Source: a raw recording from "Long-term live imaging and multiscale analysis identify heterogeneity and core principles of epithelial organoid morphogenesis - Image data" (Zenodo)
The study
The authors grow patient-derived human cholangiocarcinoma organoids and adult mouse pancreas organoids from cell clusters in matrix gel inside FEP-foil cuvettes, and image them for up to seven days, with temperature and CO2 control, to quantify behaviour from single cells to whole cultures. No treatments are compared.

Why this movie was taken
It is one of many recordings collected to document how individual organoids behave over time. It shows an untreated mouse pancreas culture (Rosa26-nTnG). Grey is nuclear tdTomato; cell outlines and lumen are unlabelled. Single panel, Zeiss Lightsheet Z.1, 20x/1.0. Each frame is a cropped maximum-intensity z-projection, so near and far walls and neighbouring objects overlap and depth is lost. 48 frames, 30 min apart (interval from the paper), cover 23.5 h; the start time after seeding is unknown. Medium was exchanged about every 48 h, at unknown times. Scale about 1.02 µm per pixel (from the paper). Contrast is fixed (gamma 0.8), with no drift correction. The region and time window were chosen by the authors from a longer recording.

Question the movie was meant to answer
How, if at all, do the organoid's size, shape, position and nuclei change over about a day?

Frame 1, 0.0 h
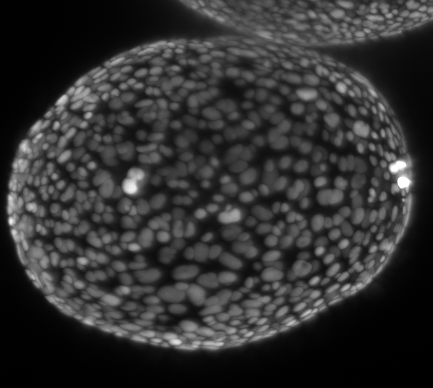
This is a mouse pancreas organoid, probably a hollow cyst of duct-like epithelium one cell thick, with its basal side facing the gel and its apical side facing a fluid-filled lumen. Every cell should carry nuclear tdTomato, because Rosa26-nTnG expresses it until Cre acts, so the signal maps cell position and nuclear shape but not identity or membranes. In other duct-type organoids, chloride and bicarbonate secretion draws water into the lumen, and the resulting pressure stretches the wall while division adds cells. Growth, leakage or rupture then depends on the balance of inflow, proliferation, junction strength and cell loss. The movie follows that balance for a day without treatment.

The organoid now looks inflated: its outline is a smooth ovoid, and nuclei at the rim lie as thin, flattened profiles in a narrow shell, as expected of a stretched epithelium. Face-on nuclei vary widely in size, which may reflect uneven spreading, cell-cycle stage or ploidy; overlap of the near and far walls exaggerates the crowding. A few compact, very bright bodies, including a cluster at one end, are probably condensed, dying cells, though mitotic cells are possible and their depth is unknown. A second organoid lies against or over one flank and could limit expansion there.

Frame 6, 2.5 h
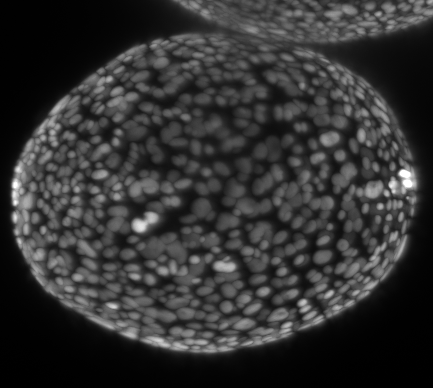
The organoid wall is turning, mainly about its long axis, probably because its epithelial cells crawl together over the matrix. Landmark nuclei across the face-on wall travel away from the neighbouring organoid by about 40-50 µm in 2.5 h, while the outline and neighbour shift far less, which argues against stage drift. Movement is steady, roughly 20 µm/h mid-wall, and the bright cluster stays at one end, as expected near a rotation pole. Nuclei beside the neighbour also slide toward the cluster end and those on the opposite flank slide away from it, so the axis is already somewhat oblique. Local groups of nuclei largely keep their arrangement, so the sheet moves coherently. In other epithelial cysts, strong cell-cell adhesion is thought to sustain such rotation [PMC12714399]; passive turning in loose gel cannot be excluded.

The ovoid's size barely changes, so inflow and leakage are probably near balance. The bright pair and the two-lobed bright nucleus on the face persist and travel with the wall, which makes ordinary mitosis unlikely and suggests attachment to the epithelium rather than free-floating debris.

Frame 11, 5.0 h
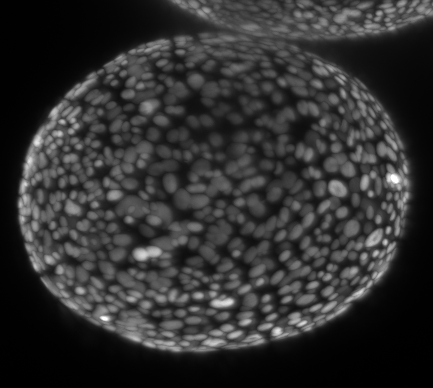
The epithelium keeps rotating, but no longer evenly along the long axis. Landmark nuclei toward the bright-cluster end still travel about 20 µm/h, whereas the bright pair nearer the other end slows from about 16 to 11 µm/h. The pair also swings from oblique to nearly parallel with the long axis, and nuclei along the flank opposite the neighbour drift toward the slower end. Together these suggest that the turn about the long axis is fading while the slower swirl across the visible face persists, so the rotation axis tilts toward the viewer, probably as collective crawling reorients, although shear within the sheet could contribute.

The terminal cluster stays close to its end of the organoid while nuclei beside it move past by about 50 µm, so its cells may be shed into the lumen or lie outside the wall rather than mark a pole, as I suggested earlier. It has fewer bright bodies now, through dispersal, fragmentation or overlap.

The outline shortens gradually by about 3% and becomes rounder, with its width barely changed. Slight fluid loss is possible, but turning of an asymmetric ovoid could explain this too; nothing indicates rupture.

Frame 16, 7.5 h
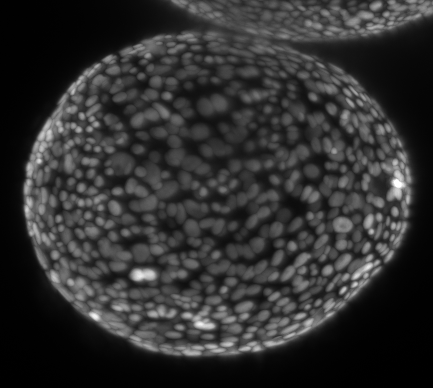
The epithelium is still turning as one sheet, more slowly, and its motion now looks increasingly like a swirl across the visible face. This supports an axis tilting toward the viewer. The ring-shaped landmark nucleus near the cluster end moves about 40 µm away from the neighbour, averaging about 15 µm/h and slowing. The bright pair averages only about 9 µm/h. Large nuclei near the neighbour also drift toward the cluster end, while those on the opposite flank move the other way. Collective crawling probably still drives this; some apparent slowing could be foreshortening.

The bright pair and two-lobed nucleus remain paired and move with their surroundings, so a stalled or slowly dying state fits better than normal division. The terminal cluster again stays put.

The organoid is rounder, about 1% shorter and 2-3% wider, with one shoulder near the cluster flattened. Its projected area has not fallen, which weakens my earlier suggestion of fluid loss and favours an asymmetric cyst turning or local reshaping of its wall.

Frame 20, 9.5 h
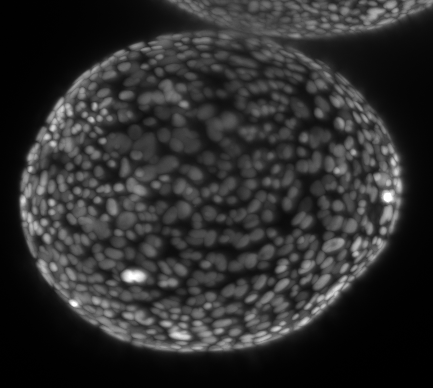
The epithelium now moves mainly as an in-plane spin, strengthening the case for a rotation axis tilted toward the viewer. Cells at the cluster end move away from the neighbour, the two-lobed nucleus slides along the opposite flank, and a bright rim nucleus climbs the outline past the slower end, all in one sense at about 12-14 µm/h. Because the rim nucleus moves along the outline, foreshortening cannot create this circulation. The spin is no faster than before, at roughly 4 degrees per hour; it dominates because the turn about the long axis has faded sharply, nuclei in the middle of the face now moving at only about 5 µm/h. Collective crawling remains the likely driver.

The terminal cluster now creeps the same way with nearby nuclei, at about 8 µm/h, so my suggestion that it was detached weakens; wall-attached dying cells are plausible. It has become one compact bright body, through condensation or overlap. The bright pair barely moves beyond a roughly 7 µm whole-organoid shift, and its lobes close up. It may sit near the new pole or be slipping relative to the wall.

The outline shrinks by only about 1-3% in each dimension, with no sign of rupture or collapse.

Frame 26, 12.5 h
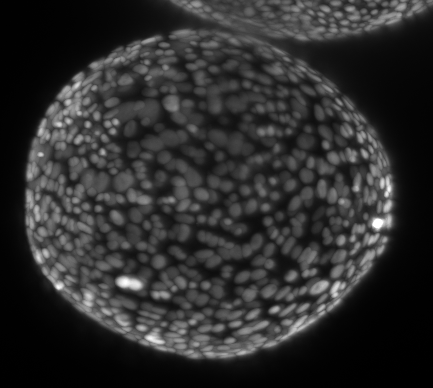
The epithelium keeps circulating around a tilted axis, whose visible pole probably lies near the bright pair. The ring-shaped nucleus, far from the pair, travels at about 15 µm/h, while the two-lobed nucleus and the bright rim nucleus, closer to it, move at only about 7-9 µm/h. The pair itself creeps at about 3 µm/h and tilts slightly in the direction of the spin, so a pole position now fits better than slipping along the wall. Its lobes separate again, so their earlier closure was probably a change in viewing angle or overlap, not fusion. The terminal bright body moves with the wall at about 10 µm/h, further supporting attachment.

The organoid becomes rounder and more angular: it shortens about 4%, widens about 3%, and its end nearer the pair flattens, with almost unchanged projected area. An asymmetric cyst turning, or local differences in wall tension or gel resistance, could explain this; net fluid loss need not. The wall stays continuous, without collapse.

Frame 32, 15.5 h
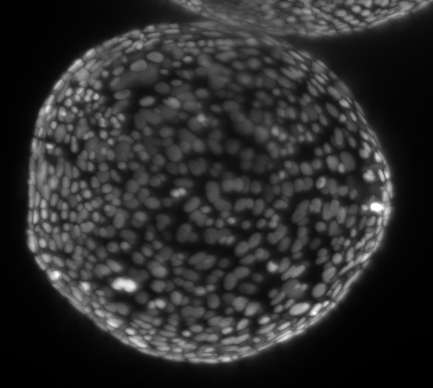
The epithelium keeps circulating in the same sense, but more slowly. The ring-shaped nucleus averages about 10 µm/h, falling from roughly 13 to 8 µm/h within the interval, while the two-lobed nucleus slows to about 5 µm/h and the bright rim nucleus to about 4 µm/h. The bright pair creeps at only 1-2 µm/h, as expected near the pole. Because both the face and the rim slow, collective crawling has probably weakened or is reorienting again; foreshortening alone is unlikely.

The terminal bright body hardly progresses until 14.5 h, then moves about 16 µm toward the neighbour, against the wall nuclei beside it. This weakens my recent case for firm attachment: it may be loosely held, extruded, or on the far wall.

The organoid shortens about 1% and widens about 3%, its flank reaching closer to the neighbour. Slight net filling is possible, but reshaping or turning could suffice. Contact might add drag, though the frames cannot test this. The wall stays continuous.

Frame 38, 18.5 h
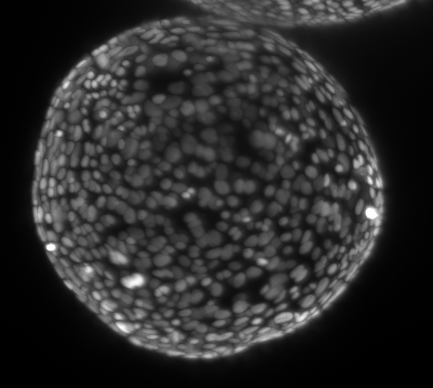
The epithelium keeps rotating in the same sense, and the slowing I described has not continued everywhere. The bright nucleus on the rim at the slower end now moves at about 9 µm/h, and nuclei on the neighbour-facing flank move toward the cluster end at about 6-8 µm/h. The two-lobed nucleus keeps sliding along the opposite flank in the same sense at about 6 µm/h, while the bright pair drifts inward at about 3 µm/h, much of it with the adjacent end wall. Nuclei in the middle of the face and toward the cluster end now move at only about 2-3 µm/h, so the nearly still region has spread beyond the pair, probably because collective crawling there has weakened.

The rim nucleus brightens into an even, rounded body, as in condensing, dying cells, although it does not get smaller and an edge-on view could contribute. A large, diffuse nucleus beside the bright pair brightens gradually until 18.0 h and then stays bright; a change within one cell or a deeper nucleus coming into view are both possible.

The organoid shortens 3-4% with its width falling by at most 1%, and its flattened end rounds up. Slight fluid loss or turning could explain this; the wall shows no rupture.

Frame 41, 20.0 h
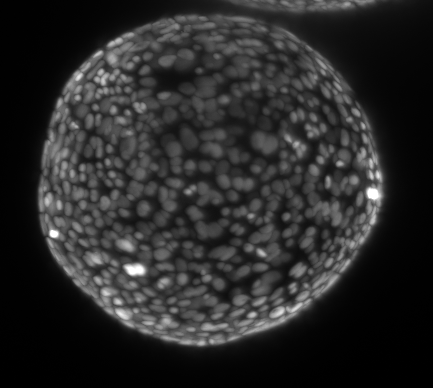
The organoid contracts slightly while its epithelium keeps turning, now slowly. Both dimensions fall together, each by 2-3% and gradually rather than abruptly, so modest fluid loss is now more plausible than reshaping alone, although turning and the unseen depth leave this open. The wall stays continuous, which fits slow leakage or reduced secretion better than rupture. The flank opposite the neighbour shifts inward by about 13 µm, but about 8 µm of that is the whole organoid moving toward the neighbour's side. The neighbour's edge recedes farther, by about 14 µm, opening a gap. Contact drag, if it mattered, should therefore ease.

Large nuclei on the neighbour-facing flank still move toward the cluster end, at about 5 µm/h. The bright pair moves at about 8 µm/h, but mostly with this shift and contraction, as does some of the bright rim nucleus's 9 µm/h, so true circulation is weak.

The terminal body travels about 20 µm toward the neighbour, again against slower wall nuclei, strengthening the case for a loosely held or far-wall cell. The rim nucleus stays compact and bright without visible fragmentation.

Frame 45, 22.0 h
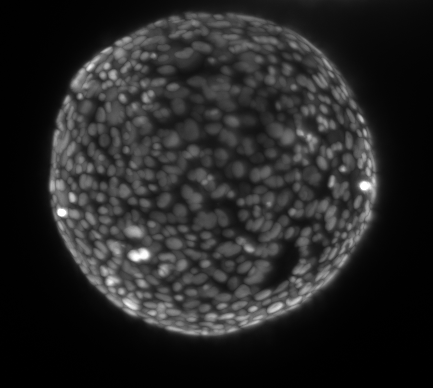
The organoid's contraction continues and now exceeds what turning easily explains: it shortens by about 4% and narrows by 2-3%, cutting projected area by roughly 6%. The loss is gradual, so slow leakage or reduced secretion remains likelier than sudden rupture; in other pancreatic organoids, a more permeable epithelium lowers lumen pressure [PMC12807866]. A small dent appears in the rim at the slower end's neighbour-facing shoulder, perhaps where the relaxing wall buckles. A nucleus-poor gap widens on the opposite flank, toward the cluster end, as large nuclei separate from rim nuclei; a stretched cell, a small breach or two sparse walls overlapping could all produce it. The neighbour recedes out of view, leaving no visible contact.

The epithelium still circulates weakly in the same sense. Neighbour-side nuclei move toward the cluster end at about 8 µm/h, while an elongated bright nucleus on the opposite half moves the other way at about 6 µm/h. The rim nucleus advances at about 11 µm/h, partly through contraction.

The terminal body now follows its shrinking wall, weakening the loosely held interpretation. The bright pair and its diffuse companion persist together, without completing division or visibly fragmenting.

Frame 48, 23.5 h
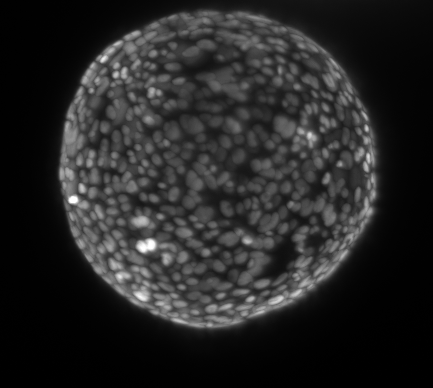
The organoid keeps contracting gradually: it shortens by another 3% and narrows by 1-2%, mainly as the slower end draws inward. Falling lumen pressure from slow leakage or reduced secretion still fits best. The shoulder dent becomes shallower, so any buckling was partly temporary, and the nucleus-poor gap persists without widening, which argues against a spreading tear.

The epithelium's rotation weakens. Neighbour-side nuclei advance at only about 4-7 µm/h, while those on the opposite flank move mostly inward with their wall. The rim nucleus still travels at about 11 µm/h, but contraction supplies much of this. The bright pair and its diffuse companion also shift inward together, unresolved.

The terminal body is bright at 22.5 h and gone by 23.0 h. At 22.5 h alone, a second, fainter compact body appears about 25 µm inside it, and it too is gone at 23.0 h; it could be a shed fragment or an unrelated cell passing briefly into dying or dividing form. The abrupt loss suits a dying cell that lysed or was shed beyond the imaged depth, so its late following of the wall did not mean lasting attachment.

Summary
The organoid is probably a hollow ductal cyst: secretion would fill its lumen, while junctions and wall tension hold the fluid in. Nuclear tdTomato shows the wall moving as a coherent sheet. From 0 to 2.5 h it turned mainly about the organoid's long axis at roughly 20 µm/h, probably by collective crawling, with a slower swirl across the visible face. From 5 to 9.5 h the long-axis turn faded while the swirl persisted, so the axis tilted toward the viewer and the motion became an in-plane circulation of about 12-14 µm/h. From about 12.5 h this circulation centred near the bright pair, and it weakened unevenly up to 23.5 h. The ovoid meanwhile became nearly round. It mostly shortened until about 18.5 h, which turning of its long axis toward the viewer could explain. Both dimensions then fell together, so slow leakage or reduced secretion is likelier late on. No abrupt collapse was seen, unlike a sister organoid in the dataset (mPO_07) that lost about 17% of its projected area within an hour and then refilled. Some bright, probably dying cells persisted, one rim nucleus brightened and rounded near 18 h, and the terminal body vanished between 22.5 and 23.0 h.

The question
The movie answers this partly. Comparing 0 and 23.5 h, the outline shortens by about 22% with almost unchanged width, so projected area falls by roughly a fifth, most steeply after 18.5 h. Shape changes clearly, from ovoid to nearly round (0, 12.5 and 23.5 h). Volume loss is less certain, because depth is missing. The organoid's centre shifts about 25 µm toward the neighbour's side, mainly after 17 h; the neighbour recedes the same way, so gel movement or stage drift may contribute, though the neighbour moves farther than the facing wall, so drift cannot explain all of it. Nuclei circulate throughout, at falling speed. I saw no clear division, and nuclear number cannot be judged from overlapping walls.

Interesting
First, the epithelium's rotation axis reorients between 5 and 12.5 h, as its long-axis turn dies away and its in-plane spin outlasts it. Cells may be renegotiating a shared direction of crawling. I am confident of the circulation and the slowing, moderately so of the tilt, and unsure of the cause. Three-dimensional nuclear tracking would test the tilt; Rac or Arp2/3 inhibition would test crawling.

Second, the bright pair stays paired for 23.5 h without dividing or fragmenting, and a diffuse nucleus beside it brightens between about 15 and 18 h. The pair could be arrested, slowly dying or binucleate, or two retained corpses. Persistence is clear; identity is not. Membrane, DNA and live caspase labels, with optical sections, would separate these.

Third, a nucleus-poor gap opens on the flank opposite the neighbour by around 22 h and remains at 23.5 h, during contraction. It could be a stretched cell, a small leak or two sparse walls overlapping. I am unsure, and the contraction may be unrelated. Membrane labelling with a fluorescent dextran leakage assay would test for a breach, and forskolin-driven swelling would test whether secretion can restore volume.

